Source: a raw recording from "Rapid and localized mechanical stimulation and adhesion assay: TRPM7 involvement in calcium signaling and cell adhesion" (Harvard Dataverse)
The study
The authors vibrate the soft gel beside human umbilical vein endothelial cells (HUVECs) with a glass probe and record intracellular calcium, comparing gel coatings in one series and TRPM7 siRNA with non-targeting siRNA in another. TRPM7 is an ion channel that also has a kinase domain.

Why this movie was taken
It is one of many single-field recordings in the siRNA series, from the TRPM7 siRNA group (siRNA given 2 days earlier, per the file name). Cells are on fibronectin-coated polyacrylamide (about 20 kPa) at 37 C. Left: DIC. Right: same field, YPet/ECFP ratio of the Cameleon FRET sensor (higher = more calcium), log scale: blue <=1.5, cyan 2.0, green 2.7, yellow 3.7, red >=5. Brightness follows sensor fluorescence; colour in dim areas is unreliable. 40x widefield, pixel size not recorded (about 0.4 µm, inferred). 36 unevenly spaced frames, 0-892 s: about 30 s apart at baseline, about 6-10 s after stimuli, then 30 s. Stimuli are logged between frames 6 and 7 (150-247 s) and frames 13 and 14 (379-462 s). Imaging was paused for each; the vibration (about 207 Hz) is not filmed and the probe position is not logged. Smoothed and background-subtracted; no bleach or drift correction.

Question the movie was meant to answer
Does the calcium ratio in the cell change after each probe vibration, and if so when, where and for how long?

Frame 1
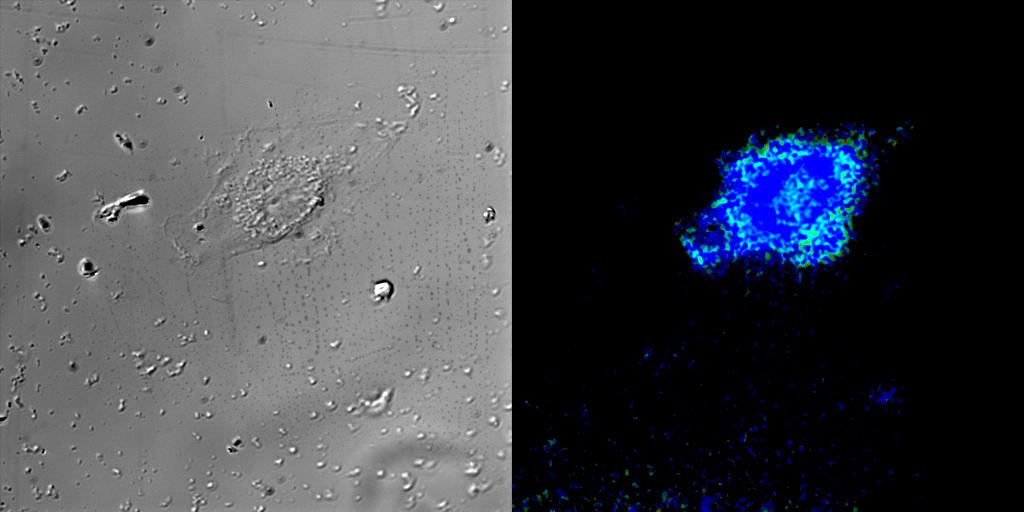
This HUVEC is alone on the fibronectin-coated gel and appears to be at rest, with low cytosolic calcium before any vibration. It is well spread: DIC shows a thick, granular, organelle-rich centre around the nucleus, thin lamellae, and a drawn-out process at one end, so its adhesions are presumably coupling it to the gel.

Endothelial cells normally hold free cytosolic calcium near 100 nM by pumping it out across the plasma membrane and into the ER. In earlier work with gel vibration, HUVECs needed extracellular calcium, stretch-activated channels and actomyosin for a global response, with phospholipase C and IP3 then releasing ER calcium [PMC3203865]. Cameleon reports this because calcium-bound calmodulin folds the sensor, raising FRET from ECFP to YPet. The experiment asks whether this response persists when TRPM7, a calcium- and magnesium-permeable channel-kinase, is targeted by siRNA; the frame cannot show how much protein remains.

The ratio is about 1.7 over the probable nucleus and the outer cytoplasm, and at or below the 1.5 floor of the scale in most of the perinuclear cytoplasm. That modest difference may reflect autofluorescence from the granules or sensor behaviour rather than a calcium gradient. Higher specks along the thin margins are where sensor signal is weakest, so I would not read them as local calcium entry. One frame cannot exclude slow spontaneous oscillations.

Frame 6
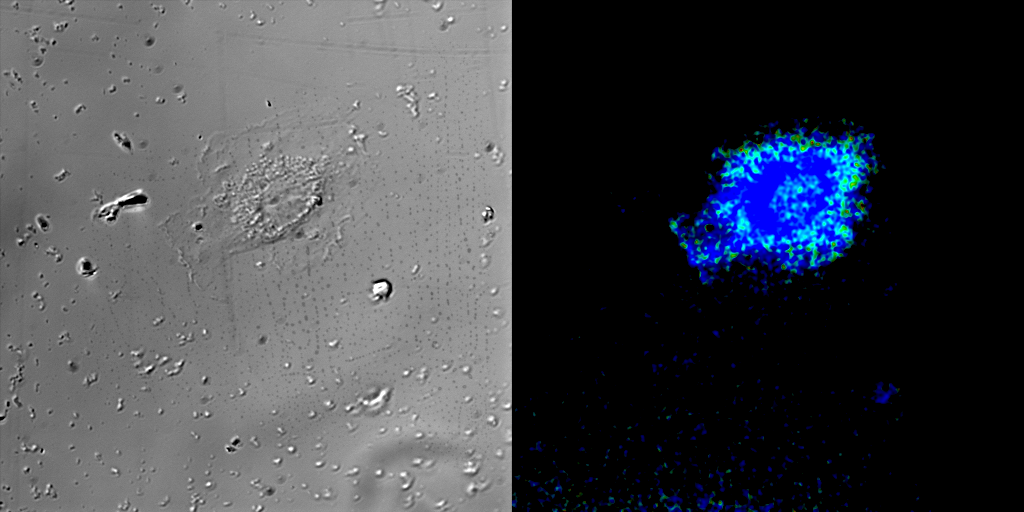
The cell keeps its bulk calcium at rest through this unstimulated period while its edges remodel. The ratio stays near 1.7 over the probable nucleus and outer cytoplasm and at or below about 1.5 around the nucleus, varying by less than 1% overall, with no cell-wide rise or spreading wave. Influx and leak are therefore probably balanced by pumping, although transients shorter than the roughly 30 s sampling could be missed.

The drawn-out process pulls back toward the cell body by some 17 µm, about two thirds of it in the first 60 s, leaving a compact, lumpy tip that keeps drawing in more slowly. A small scrap stays fixed to the gel as the tip moves away, as expected when a retracting cell tears free of an adhesion and leaves membrane behind. Elsewhere the lamellae redraw their outlines, with folds appearing along the margins. Release of tip adhesions under actomyosin tension probably drove the retraction, with actin turnover reshaping the lamellae. TRPM7 has been linked to contractility and adhesion in other cells, yet HUVECs stably silenced for TRPM7 keep their actin fibres organized [PMC10052067], and one cell cannot link this retraction to the siRNA.

Higher specks at the retracting tip and along one flank remain in thin, weak-signal cytoplasm, so they are poor evidence for local calcium entry. The cell enters stimulation calm in calcium but not mechanically static.

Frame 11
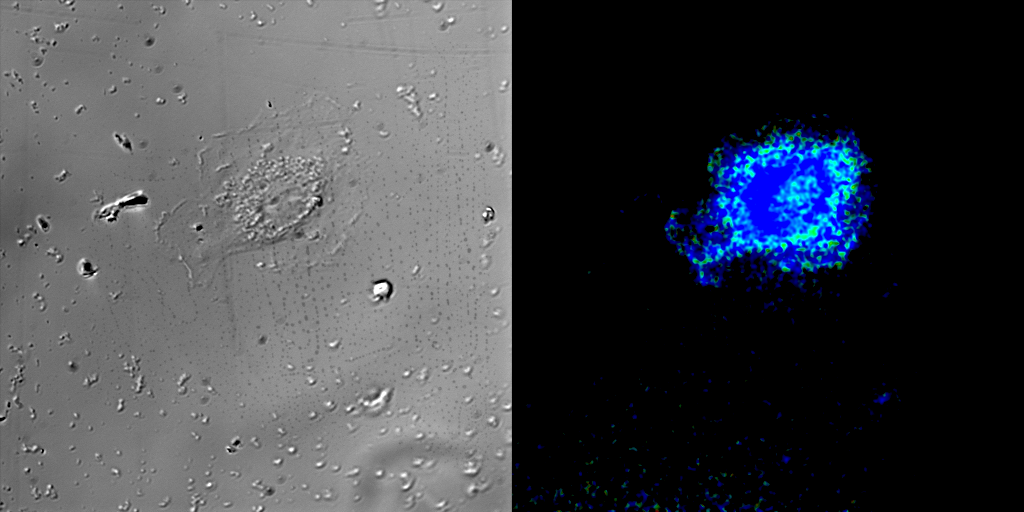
The cell shows at most the tail of a very small calcium rise after the first vibration, not the large global response that vibration can evoke. In the first frame after the pause (about 150 to 247 s in real time) the ratio is up about 3% across the well-labelled cell and about 6% over the probable nucleus, while the short process reads about 12% higher. Roughly half of this is gone within the next 6 s and the process is back to baseline by about 40 s; later whole-cell values wander within 2% of rest. In earlier work with this method, changes within 10% of the basal ratio were scored as no response [PMC3203865].

Because the nucleus shows it too, the first rise is probably not just edge noise; it fits a small load already being cleared by the pumps. The perinuclear cytoplasm stays near the 1.5 floor of the scale, where a small rise would be partly hidden. A larger, brief peak during the pause would be missed, so the weak response cannot be pinned on TRPM7 loss. Something did disturb the gel surface, since a debris cluster beyond the short process is displaced across the pause.

The cell stays attached: one lamella advances beyond its earlier edge and a curved fold forms at the process, probably continuing actin turnover rather than vibration-induced retraction.

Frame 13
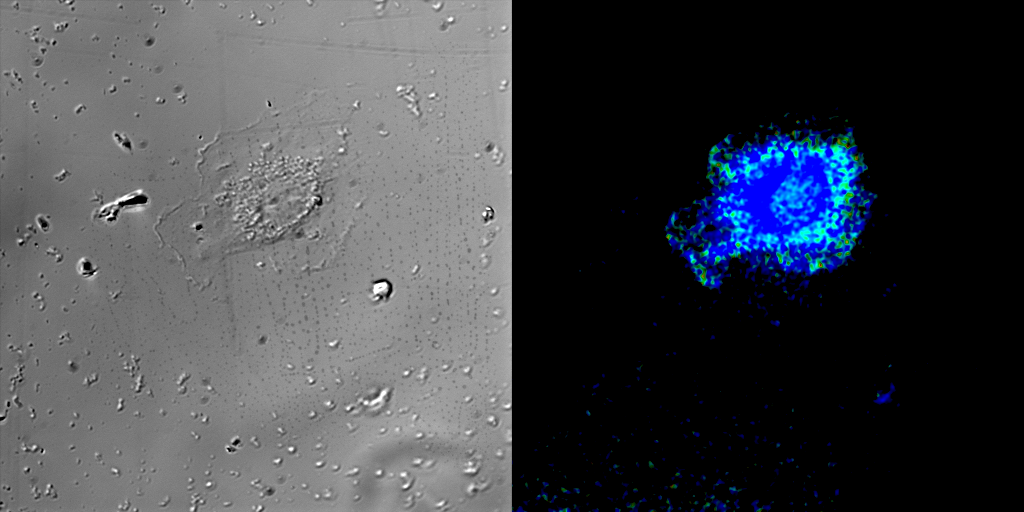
The cell is still at calcium rest, with no delayed rise or oscillation in the bulk cytoplasm after the first vibration. The perinuclear ratio stays at or below about 1.5 and the probable nucleus a little higher, as before stimulation. By the acquisition log this is the last frame before the second pause, about 379 s in real time and some 130 s after imaging resumed, so the second stimulus starts from a low baseline. Pumping probably still balances leak and influx, though the sampling is again about 30 s apart.

The lamellae stay spread while their margins change: between the last two frames, the rim of the short process and the adjoining margin resolve into nearly continuous ridges, with another on the opposite flank. Actin-driven ruffling, or slight retraction thickening the rim, probably explains this, although a small focus shift could sharpen the ridges. The higher specks on that flank are in weak-signal cytoplasm and resemble earlier flicker, so they do not link ruffling to calcium entry.

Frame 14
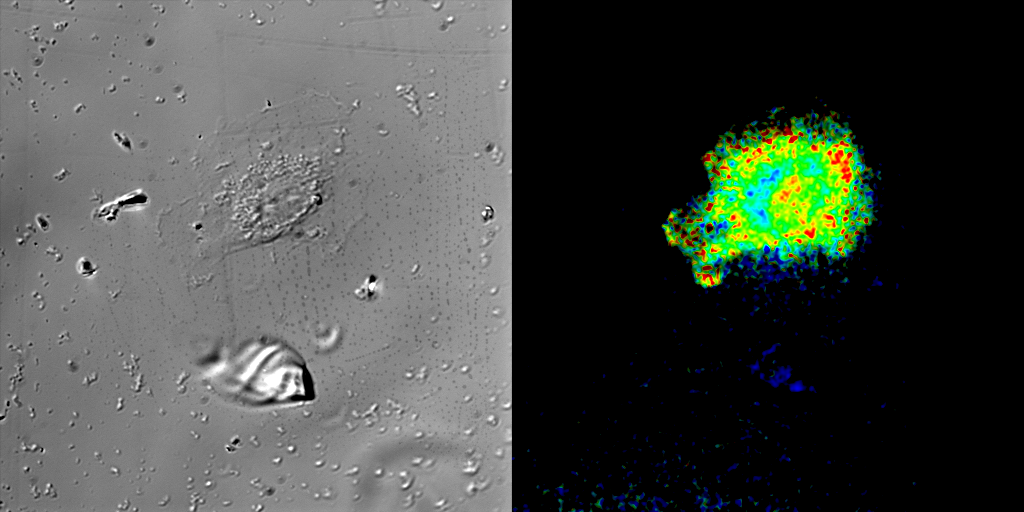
The cell is now in a strong, cell-wide calcium elevation, its first clear response. Across the second stimulus pause (about 379 to 462 s in real time), the ratio climbs by about 80%, from near 1.65 to nearly 3 on average: about 3.3 over the probable nucleus, where calcium probably enters through nuclear pores, and in the outer cytoplasm, and about 2.3 in the perinuclear cytoplasm, which started lowest. Every well-labelled part of the cell rises and opposite sides match, so this is not edge noise and no gradient from an entry site remains.

The onset went unfilmed, so membrane influx cannot be separated from IP3-driven store release, nor this frame called the peak. In vibrated HUVECs generally, influx through stretch-activated channels was needed first and PLC-dependent ER release then made the signal global [PMC3203865]. Vibration is the likely trigger, though a spontaneous transient or membrane damage remains possible. If knockdown worked, other channels, store release or residual TRPM7 could carry the response.

A large, wrinkled refractile structure, absent before the pause, now lies on the gel some 25-30 µm from the cell, and loose material floats beside it. It is probably gel buckled or torn where the probe sat, or deposited debris, so this stimulus may have been harsher than the first. The cell still stays spread without gross retraction, while its rim ridges become fainter and broken.

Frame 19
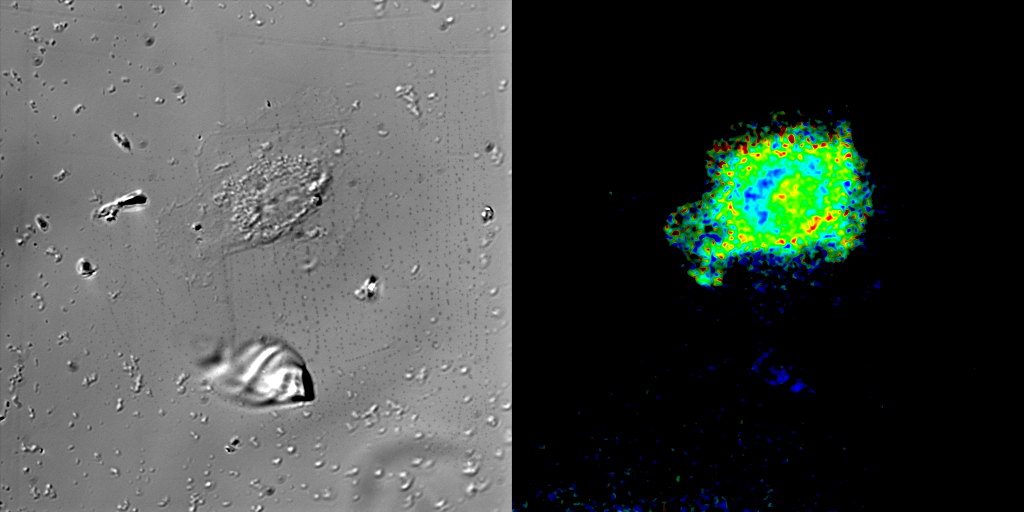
The cell begins clearing the calcium it gained across the second stimulus, but most of the rise remains. From the first frame after the pause the ratio falls everywhere for about 20 s, from nearly 3 to about 2.6 on average, and then barely changes to the end of this 36 s stretch. Only about a quarter of the ratio increase has gone. The perinuclear cytoplasm eases from about 2.3 to 2.1, still well above its resting value at or below about 1.5, while the probable nucleus and outer cytoplasm stay near 2.9-3.0.

The early fall suggests the peak came at or before imaging resumed. SERCA and plasma membrane pumps probably remove the first load, and the abrupt halt well above rest suggests that continued entry, perhaps store-operated, or further release now offsets them.

The cell stays spread with no gross contraction, and no second rise or wave appears. Its rim ridges become less distinct. The refractile body at the nuclear edge drifted steadily in from outside, so it is not a bleb.

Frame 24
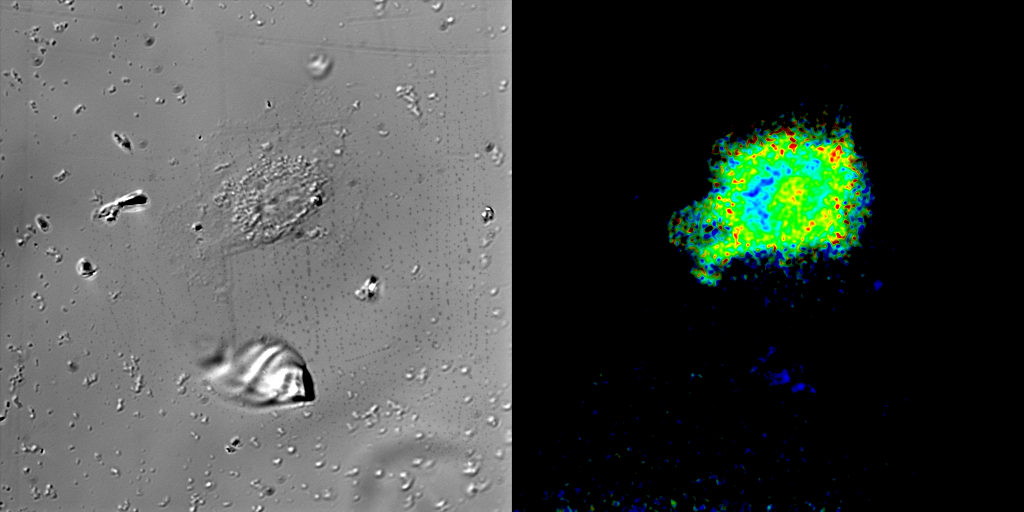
The cell has stopped clearing calcium and is holding a plateau above rest. The ratio stays near 2.9 over the probable nucleus and outer cytoplasm and near 2.1 in the perinuclear region, against about 1.7 and at most 1.5 before the second vibration, with no trend over these roughly 34 s. About three quarters of the original ratio increase is still present. Slight rises toward the periphery are no larger than frame-to-frame flicker, so I would not call them a second response.

Calcium entry or leak now probably balances pumping at a higher level. Cameleon-type sensors decay within about 1-4 s in other work [PMC4235368], so slow unbinding is an unlikely cause. Store-operated entry through Orai channels, other mechanosensitive channels, residual TRPM7 or a small membrane leak could sustain it.

The cell remains spread without gross contraction. The ridges along its margins have largely faded while the organelles stay sharp, so ruffling has probably subsided during the calcium elevation rather than merely gone out of focus. The refractile body drifts off beyond the cell, confirming it was not a bleb.

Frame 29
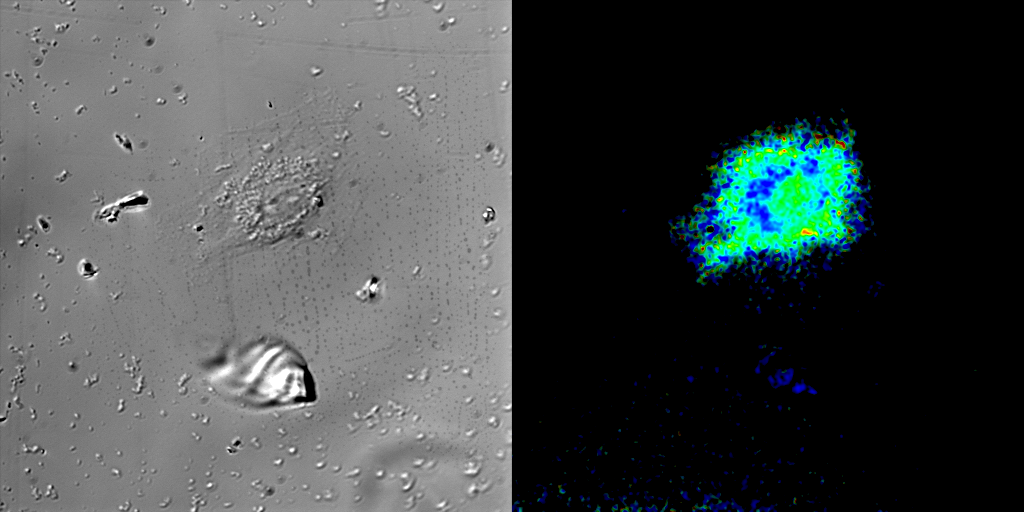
The cell is now leaving its calcium plateau and moving slowly back toward rest. The ratio barely changes over the first 30 s, then falls steadily over the next two minutes, from about 2.6 to 2.15 on average. The probable nucleus and outer cytoplasm fall together from about 2.9 to 2.3, so the nucleus does not lag, and the perinuclear region falls from about 2.1 to 1.8, still above its pre-vibration value of at most about 1.5. Some 220 s after imaging resumed, about 40% of the original ratio increase remains.

Pumping now probably exceeds entry, as expected if store-operated or mechanosensitive channels close once stores refill or the stimulus fades. The matching fall in nucleus and cytoplasm fits free calcium exchange through nuclear pores. The steady fall argues against a lasting open membrane tear, though a small leak could have resealed. YPet bleaching is an unlikely main cause, since the ratio held flat both before stimulation and on the plateau.

The cell remains spread. Fine folds show faintly along one lamella, but the continuous rim ridges seen before the second vibration have not returned, so ruffling probably stays low. Fading sensor signal in the short process does not establish retraction.

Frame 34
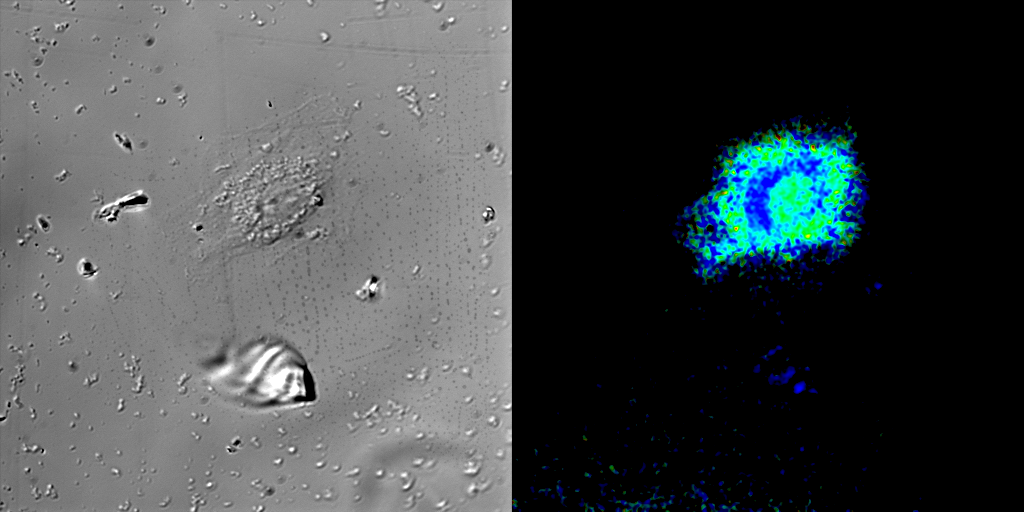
The cell's calcium recovery slows and nearly stalls above rest. The ratio falls from about 2.15 to about 2.0 over the first 90 s of this stretch, then hardly moves for the last minute. The probable nucleus and outer cytoplasm settle near 2.1, against about 1.7 before stimulation, and the perinuclear region near 1.7, against at most about 1.5. Some 370 s after imaging resumed, a little over a quarter of the original ratio increase remains.

SERCA and plasma membrane pumps have probably come back into balance with entry, but at a higher set point than before, perhaps because some channels or a small leak stay open or stores are still refilling. The excess is spread through the whole well-labelled cell, including the nucleus, so it is not calcium trapped in one compartment. Bleaching is an unlikely explanation, because the ratio stayed nearly flat for over 350 s before the response; without a calibration, the excess cannot be turned into a concentration.

No oscillation or second rise appears. The cell stays spread, with faint folds along one lamella and at the process tip but no return of the continuous rim ridges. Recovery without collapse makes lasting gross membrane damage unlikely, but does not identify the entry route.

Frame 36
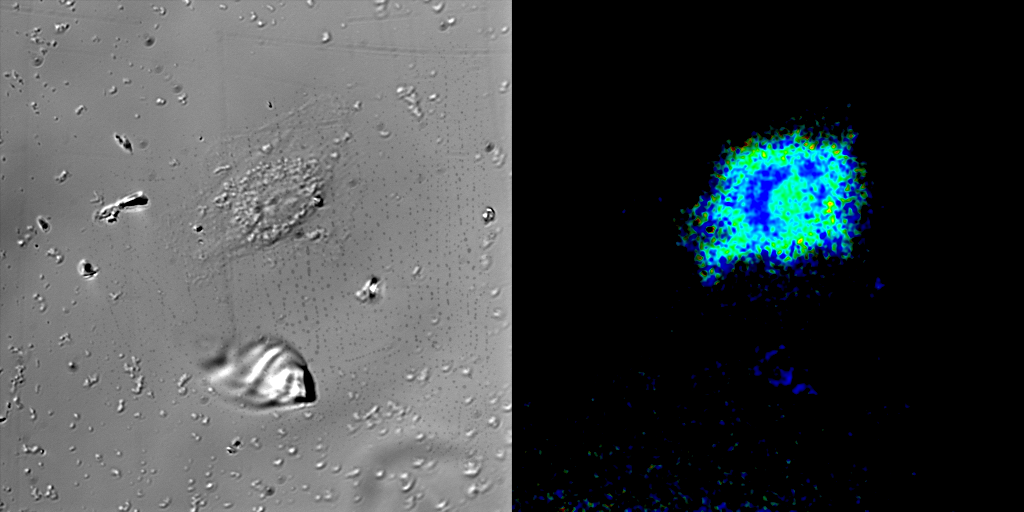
The cell is holding calcium slightly but clearly above its original rest, so recovery is incomplete when the recording ends. The ratio averages just under 2, against about 1.63 at the start: near 2.1 over the probable nucleus and outer cytoplasm and near 1.65-1.7 in the perinuclear region. Only a slight further decline shows between frames, so efflux and entry are probably close to balance at a raised level. The ratio was stable for minutes before the response, so bleaching is a poor explanation for an excess in this direction. The cell remains spread, with no clear retraction or new protrusion.

Over the whole recording, the cell shows only a few per cent change after the first vibration, then one large elevation after the second. That elevation falls partly within about 20 s, holds a plateau for about 80 s, declines over the next two to three minutes and leaves about a quarter of the ratio increase about 430 s after imaging resumed. The unfilmed pauses hide its onset and any brief first response. If TRPM7 was depleted, this cell could still raise calcium, but without its protein level the movie cannot tell what TRPM7 contributes.

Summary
This HUVEC keeps resting calcium low by balancing entry and leak against SERCA and plasma membrane pumps. Cameleon reports the balance as a ratio. Times here are real acquisition times. Before stimulation (0-150 s) the bulk ratio is steady near 1.6, while the cell pulls in its drawn-out process by some 17 µm and remodels its lamellae. After the first vibration (pause 150-247 s) the ratio is only about 3% above rest. Across the second (379-462 s) calcium rises cell-wide, to nearly 3 on average and about 3.3 in the nucleus and outer cytoplasm. It falls to about 2.6 within 20 s, holds there until about 562 s, declines to about 2.0 by 712-772 s and then nearly stalls. At 892 s the ratio is still just under 2, so about a quarter of the increase remains. Pumping probably clears the first load and continued entry holds the plateau. The cell stays spread throughout, but its rim ridges fade during the elevation and do not clearly return.

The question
The movie answers this partly. After the first vibration there is a change of only about 3% cell-wide, 6% over the nucleus and 12% in the short process, mostly gone within tens of seconds. This is below the 10% that earlier work with this method counted as a response [PMC3203865]. After the second, calcium is raised by about 80% in ratio throughout the cell, least in the perinuclear region, with no gradient left in the first frame. It decays partly, plateaus, and remains above rest some 430 s after imaging resumed; bleaching does not explain this, because the ratio was steady before the response. Onset, true peak and any brief first response lie in the unfilmed pauses. Vibration is the likely trigger, but a spontaneous event is not excluded. Other recordings in the series vary within both groups: one TRPM7 siRNA cell shows a strong wave starting at one end and another almost no change, while one non-targeting cell rises clearly and stays raised and another changes by only about 4%. One cell therefore cannot show what TRPM7 contributes.

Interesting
1. Calcium decays in stages: a partial fall in about 20 s, a plateau of about 80 s, a decline over two to three minutes and a lasting offset. In HUVECs vibrated on gels, influx through stretch-activated channels was needed before PLC-dependent store release [PMC3203865], so store-operated or mechanosensitive entry could hold the plateau. I am confident in the shape, not the cause. Removing external calcium or blocking Orai during the plateau would test it.

2. Only the second vibration is followed by a large response. The first might prime the cell, but the second may simply have been stronger: a large wrinkled structure, either deformed gel or deposited debris, appears near the cell across that pause. I am sure of the difference and unsure of priming. Repeating measured stimuli while filming, with sham pauses and a membrane-integrity dye, would separate these.

3. The process retracts before stimulation without a detectable bulk calcium rise, leaving a scrap on the gel, so local adhesion release or Rho-driven contractility may suffice. Retraction is clear; calcium independence is tentative because fast or local signals could be missed. Faster imaging with a membrane-targeted sensor, ROCK inhibition and calcium chelation would test this.

